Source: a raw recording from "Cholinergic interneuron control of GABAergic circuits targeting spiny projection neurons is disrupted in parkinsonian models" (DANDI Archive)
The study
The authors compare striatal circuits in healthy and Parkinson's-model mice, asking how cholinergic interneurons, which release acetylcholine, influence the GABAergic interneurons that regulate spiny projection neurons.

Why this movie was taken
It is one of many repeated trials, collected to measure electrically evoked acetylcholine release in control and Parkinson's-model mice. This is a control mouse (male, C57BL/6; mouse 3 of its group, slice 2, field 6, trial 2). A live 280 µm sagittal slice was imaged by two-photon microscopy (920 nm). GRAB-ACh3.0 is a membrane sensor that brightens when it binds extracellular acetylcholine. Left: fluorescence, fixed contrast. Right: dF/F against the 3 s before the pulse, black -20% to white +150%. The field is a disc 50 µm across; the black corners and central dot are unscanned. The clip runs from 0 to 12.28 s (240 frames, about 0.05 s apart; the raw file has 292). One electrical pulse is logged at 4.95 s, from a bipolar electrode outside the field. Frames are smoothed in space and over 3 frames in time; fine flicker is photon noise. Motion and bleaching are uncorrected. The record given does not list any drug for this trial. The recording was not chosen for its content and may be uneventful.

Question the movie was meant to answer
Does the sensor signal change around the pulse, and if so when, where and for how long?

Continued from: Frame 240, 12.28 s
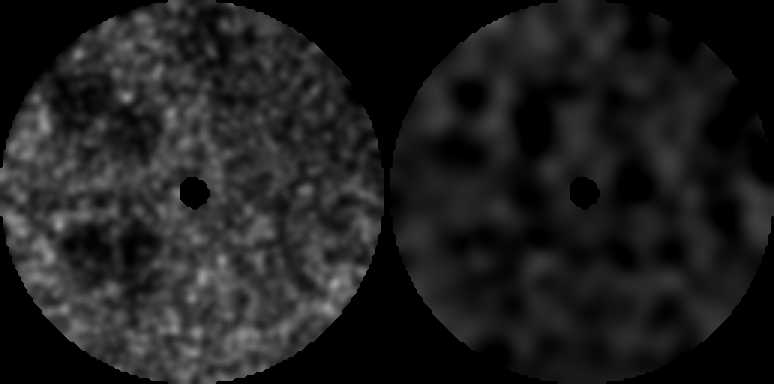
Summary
Striatal acetylcholine comes mainly from cholinergic interneurons, whose highly branched axons fill the neuropil; GRAB-ACh3.0 reports release against clearance, filtered by its own kinetics. The neuropil rested without coordinated release until 4.83 s. Around the 4.95 s pulse, the sensor rose field-wide (4.88-4.98 s), crested at 4.98-5.04 s at roughly 70-90% dF/F (field average about 77%), about halved by 5.14-5.19 s and was nearly back by 5.60 s. It reached baseline by about 5.86 s, decaying with a time constant near 0.2 s. The simplest account is one synchronous axonal volley, triggered directly or through excitatory inputs, then removal by acetylcholinesterase and diffusion. Dim, probable cell bodies gained less than half as much light as neuropil, in proportion to their low resting signal, as sensor-poor interiors should; an elongated dim band, perhaps a vessel, responded weakly even in proportion.

The centre led the edge by about one frame on both rise and fall. The same centre-first order appears in other recordings of the study, so it probably reflects scan order, with the edge sampled before the centre in each frame, rather than release starting centrally. The scan direction is not given.

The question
The movie answers this clearly for this trial: the sensor signal rises around the pulse, almost everywhere in the neuropil. Frames from 0 to 4.62 s show noise and a slow decline; 4.88 and 4.93 s show onset, 4.98-5.04 s the crest, 5.09-5.45 s the decay, and 5.60-5.86 s the return. Most of the response lasts about 0.5-0.65 s, with a faint tail to about 0.9 s. Onset appears slightly before the logged pulse because of three-frame smoothing; allowing for that, it falls in the frame labelled 4.93 s, which probably spans the pulse, so latency is under about 0.05 s and not resolved further. Location is only partly answered: no distinct release hotspot is resolved. One trial also cannot show repeatability or mechanism.

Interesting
1. Release looks broad and fairly even across the neuropil (4.98-5.04 s). Dense axons releasing together could produce this, with diffusion smoothing out individual sites. I am confident of the breadth, but not of the scale of the sites. Faster scanning, weaker pulses and averaged trials could test it.

2. A sensor-rich structure at the field's margin reached about 130%, and its surroundings stayed near 30-45% from 5.29 to 5.45 s, two to three times the level elsewhere, before catching up by 5.60 s. Its higher peak does not fully explain this. It could mark slower local clearance, briefly prolonged release or both. Confidence is moderate that the excess is real, low for its cause. Repeat trials, saturating acetylcholine and an acetylcholinesterase blocker could separate these.

3. No rebound followed the volley. The signal ended about 5% below baseline, but it was sinking at a similar pace before the pulse, so slight bleaching is the likeliest cause. Cholinergic interneurons may have resumed ordinary firing, or a pause may be too small to detect. Confidence is moderate for the absence of a large synchronous rebound, low for the absence of a pause. Cell-attached recordings during imaging, averaged bleach-corrected trials and a muscarinic blocker to calibrate tonic sensor signal could test this.

